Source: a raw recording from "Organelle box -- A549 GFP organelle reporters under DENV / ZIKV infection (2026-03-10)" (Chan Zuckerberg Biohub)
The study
Live A549 human lung adenocarcinoma cells, each well carrying one GFP-tagged organelle marker, were imaged in 3D every 6 h on a spinning-disk confocal, in uninfected wells and in wells given dengue or Zika virus.

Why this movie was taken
It is one field of many in a general imaging collection, not chosen for an event, and may be uneventful. It comes from well D5 (Zika virus; 16 fields with this marker). Uninfected (wells A5, B5) and dengue (C5) fields share its layout and fixed contrast. Left: GFP-tagged G3BP1, a marker for stress granules, as a maximum projection that may not span the whole cell depth (gamma 0.7; brightest parts can saturate). Right: label-free phase, one plane, reconstructed from brightfield. Scale 0.353 µm per pixel. Only 4 frames, at 0, 6, 12 and 18 h after the first; filming began a few hours after virus was added, exact delay and dose not given. No channel shows which cells are infected. Cells can move, divide or detach unseen between frames. Bleaching, drift and focus are uncorrected; fields of one well may overlap and are not independent replicates.

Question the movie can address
Do the distribution and brightness of GFP-G3BP1, and the shape and number of cells, change or stay the same over 18 h in a Zika-infected well, and how does this compare with the other conditions?

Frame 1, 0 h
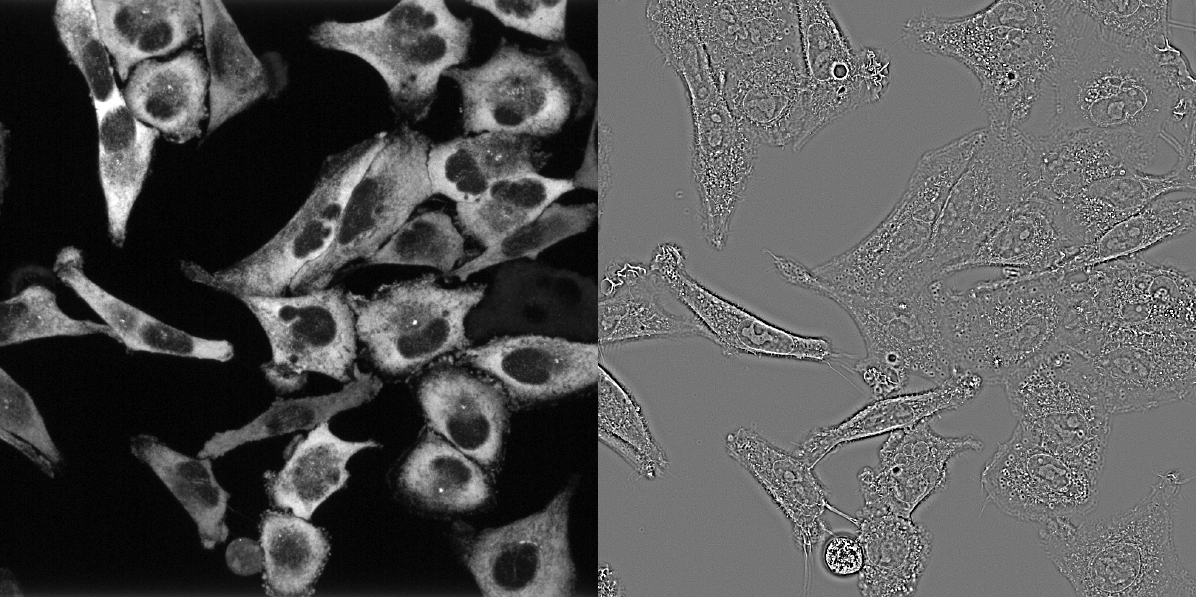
These A549 lung adenocarcinoma cells carry GFP-tagged G3BP1, an RNA-binding protein that normally stays dispersed in the cytoplasm. When stress blocks translation initiation, mRNAs leave their ribosomes, and G3BP1 binds them and condenses with them into stress granules. Zika virus replicates on ER membranes, and its double-stranded RNA can activate the kinase PKR, which shuts down initiation. Yet in other studies Zika often suppresses granule assembly, and its RNA and capsid can bind G3BP1. The experiment therefore asks whether G3BP1 condenses, stays dispersed or changes in amount as infection proceeds, and whether the cells survive.

At this point, a few hours after virus was added, most cells show no widespread granule response: G3BP1 fills the cytoplasm and is largely excluded from the nuclei. Several cells hold one compact G3BP1 focus beside the nucleus, in a zone with less G3BP1. A single juxtanuclear spot is unlike the many scattered granules of a classic stress response; it could mark the centrosomal region or an aggregate, and cannot be assigned to infection. Brightness differs greatly between neighbours, probably reflecting reporter expression. Most cells are spread and attached, some with lobed nuclei; one rounded, coarsely granular cell with weak G3BP1 is possibly dying.

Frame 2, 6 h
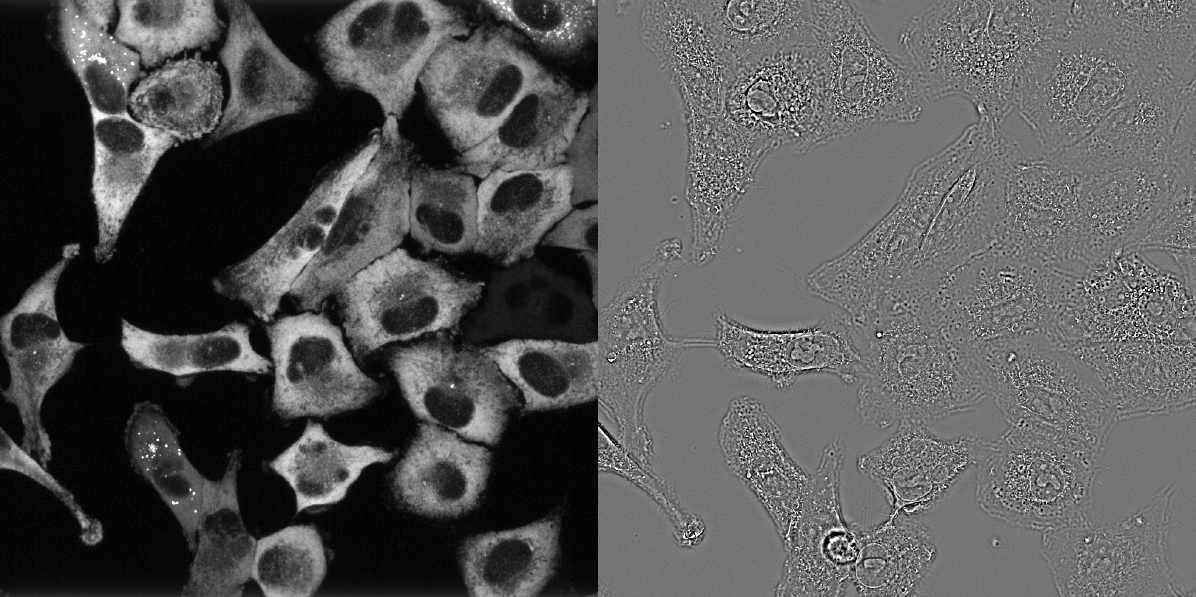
A minority of cells have now condensed G3BP1 into many bright, scattered cytoplasmic foci, while most keep it dispersed. Three cells show this clearly: the upper of the elongated pair, one cut off by the field's upper edge, and a weakly expressing cell near the lower border. The first and last lacked such foci at 0 h. Their number and spread fit stress granules, so translation initiation may have stalled in these cells, perhaps through PKR sensing viral RNA. A second reading is possible: in A549 cells given double-stranded RNA, the antiviral nuclease RNase L produces small punctate G3BP1 bodies instead of classic stress granules (PMC7008361). Infection is not marked, however, and other stresses could do the same. Neighbours sharing the medium stay diffuse, so the trigger or threshold seems to differ cell by cell; this could reflect uneven infection or viral suppression of granules.

The juxtanuclear focus persists in a central cell, now as a close pair, which fits a centrosomal site but does not prove it. Most cells remain attached and have shifted or changed shape. One beside the granule-bearing pair keeps its spread area but has a ruffled edge, a coarse phase texture and about a quarter less summed G3BP1 signal, possibly an early sign of stress.

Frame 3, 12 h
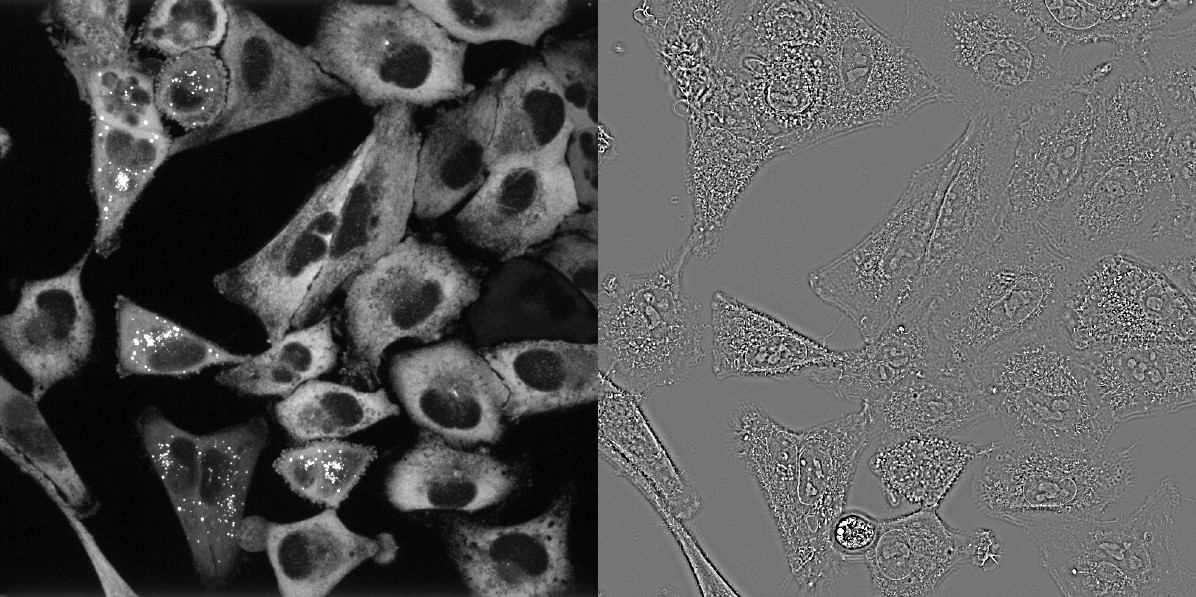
More cells have condensed G3BP1 into scattered granules, so a growing minority, not the whole sheet, is responding. The lower cell of the elongated pair, the ruffled cell and the spindle cell beside the gap were diffuse at 6 h and are now granular; the star-shaped cell below has probably converted too, with clustered foci and a blebbed edge. The ruffled and star-shaped cells have shrunk as they converted, and the ruffled cell's conversion supports its earlier texture change as a sign of stress. Staggered onset fits infection advancing at different rates but does not prove it. Granules alone do not show how far translation has fallen: in Zika-infected A549 cells PKR marks eIF2α, yet one study found no general translation arrest (PMC10653888).

Near the lower border, granules now surround two weakly expressing nuclei with a visible border between them. This is probably the cell granular at 6 h plus a dim neighbour that was diffuse then, which would be a further conversion. At the upper edge, a diffuse cell now lies where the granular one was, so that cell moved away or its foci dissolved.

Most neighbours remain diffuse and attached. Where one large cell sat centrally, two smaller ones now lie, so it may have divided. One central cell has lost its juxtanuclear pair, while its neighbour keeps a single site, now short and rod-like.

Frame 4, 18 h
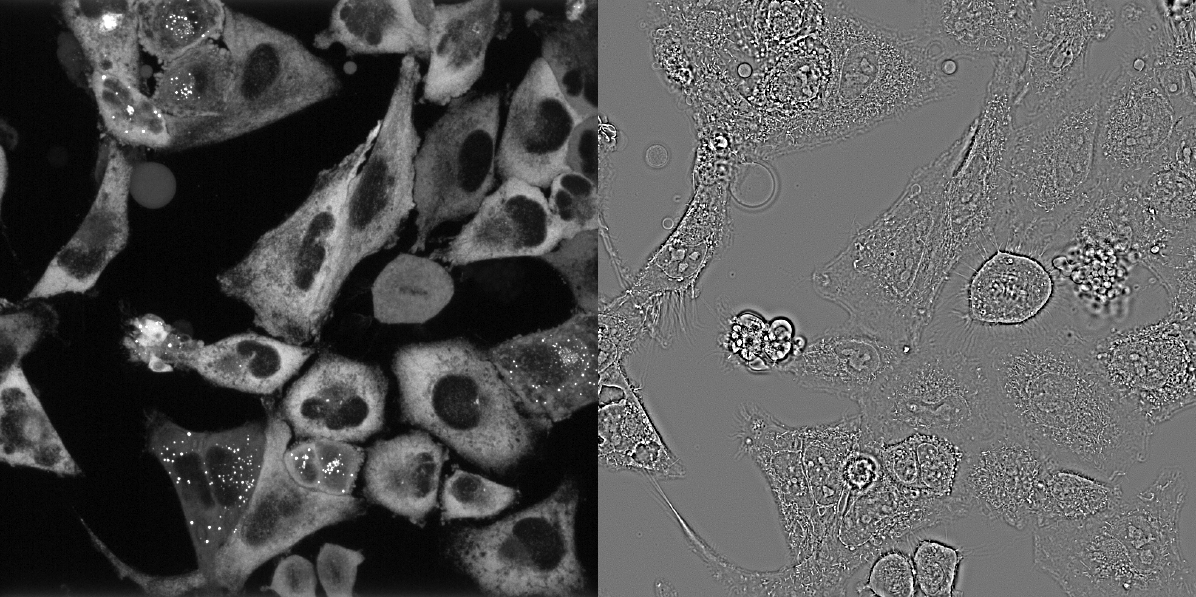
Cell death now accompanies the granule response, while other cells still divide. The spindle cell beside the gap, granular at 12 h, has apparently collapsed into a cluster of blebs with condensed G3BP1, as in apoptosis. The lower cell of the elongated pair is no longer in place: refractile material, a smooth pale sphere about 16 µm wide and a diffuse neighbour occupy its site, so it has probably died or detached. The sphere may be a large bleb carrying soluble G3BP1. A nearly G3BP1-negative, coarse-textured cell has probably died too, leaving vesicular debris; it showed no granules, though its reporter may be too weak to reveal them.

The response is still recruiting cells. The cell above the ruffled one, diffuse at 12 h, is now granular, and a cell at the right edge has probably converted in place. Granules do not guarantee rapid death: both members of the weakly expressing pair keep them, the ruffled cell remains spread, and the star-shaped cell remains attached although smaller.

The central cell that lost its juxtanuclear pair has probably become the rounded mitotic cell, which shows a chromosome plate amid diffuse G3BP1; this fits those foci having marked centrosomes. Two smaller cells toward the lower right and two rounded cells at the lower border may be daughters.

Most cells remain diffuse. Uninfected fields filmed alongside contain no such granular cells, which ties the response to the virus-treated wells without showing which cells are infected.

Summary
G3BP1 normally stays dispersed in the cytoplasm. When translation initiation stalls, released mRNA binds G3BP1 and the two condense into stress granules. In other systems, viral double-stranded RNA can trigger this through PKR, although Zika often suppresses it; in A549 cells RNase L can instead produce small G3BP1 bodies distinct from stress granules (PMC7008361).

At 0 h nearly all cells kept G3BP1 diffuse, some with one spot beside the nucleus. By 6 h three cells held scattered granules. By 12 h more had converted, including the lower cell of the elongated pair, the ruffled cell and a spindle cell, and conversion continued to 18 h. It was staggered, so the trigger or threshold probably differs between cells.

At 18 h the spindle cell had apparently broken into apoptotic-looking blebs, and the lower cell of the pair had probably died or detached. A nearly G3BP1-negative cell had probably died too. Yet other granular cells remained attached, another cell was in mitosis, and most cells were still diffuse. Granule formation therefore accompanied some deaths but neither guaranteed rapid death nor preceded every death visibly.

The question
Largely answered at the level of wells. G3BP1 distribution changes: scattered granules are absent or nearly so at 0 h, clear in three cells at 6 h, in roughly seven or eight at 12 h and in a similar or slightly larger minority at 18 h. Typical cell brightness drifts down by about 14% over 18 h, with bleaching uncorrected; uninfected fields fell by 0 to 10%, so no field-wide change specific to infection is shown. Most cells keep their spread shape, but some granular cells shrink, and blebbing and debris appear at 18 h. Cell number shows no clear net trend, because death, probable division and migration overlap. In comparison, three uninfected fields from two wells show no cell with scattered granules at any time, only juxtanuclear spots, and their cells spread and become more crowded. A second Zika field and a dengue field gain many granular cells by 12 h and keep them at 18 h. The response is therefore associated with the virus-treated wells and is not unique to Zika. One well per virus and no infection marker leave open which cells are infected and whether virus acts directly.

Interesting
First, granule-bearing cells cluster at the upper left, beginning with one cell of the elongated pair at 6 h and including neighbours at 12 and 18 h. This could reflect local viral spread, shared lineage or chance. Confidence is low to moderate. Staining for Zika envelope and double-stranded RNA, mapped across many fields, with PKR and RNase L knockouts, would test it.

Second, the lower cell of that pair and the spindle cell lose about half their diffuse cytoplasmic brightness where sampled as granules form between 6 and 12 h, while signal over the nucleus rises. The spindle cell's area is unchanged, so spreading does not explain its loss. G3BP1 may be moving into granules and partly into the nucleus, or total reporter may be falling; summed signal drops by roughly 15 to 25%, but saturated granules hide some of it and cell thickness is unknown. The dimming is clear, its cause uncertain. Unsaturated 3D intensity and FRAP would separate these.

Third, the weakly expressing pair near the lower border shows granules at 12 and 18 h, and one member probably already at 6 h. They may be unusually stable or may dissolve and reform unseen; a granular cell at the upper edge at 6 h had no granular counterpart there at 12 h. I am confident of their presence at each time, not their continuity. Imaging every few minutes, then adding cycloheximide, would show whether they still exchange mRNA with polysomes, and TIA1 staining would help tell stress granules from RNase L bodies.

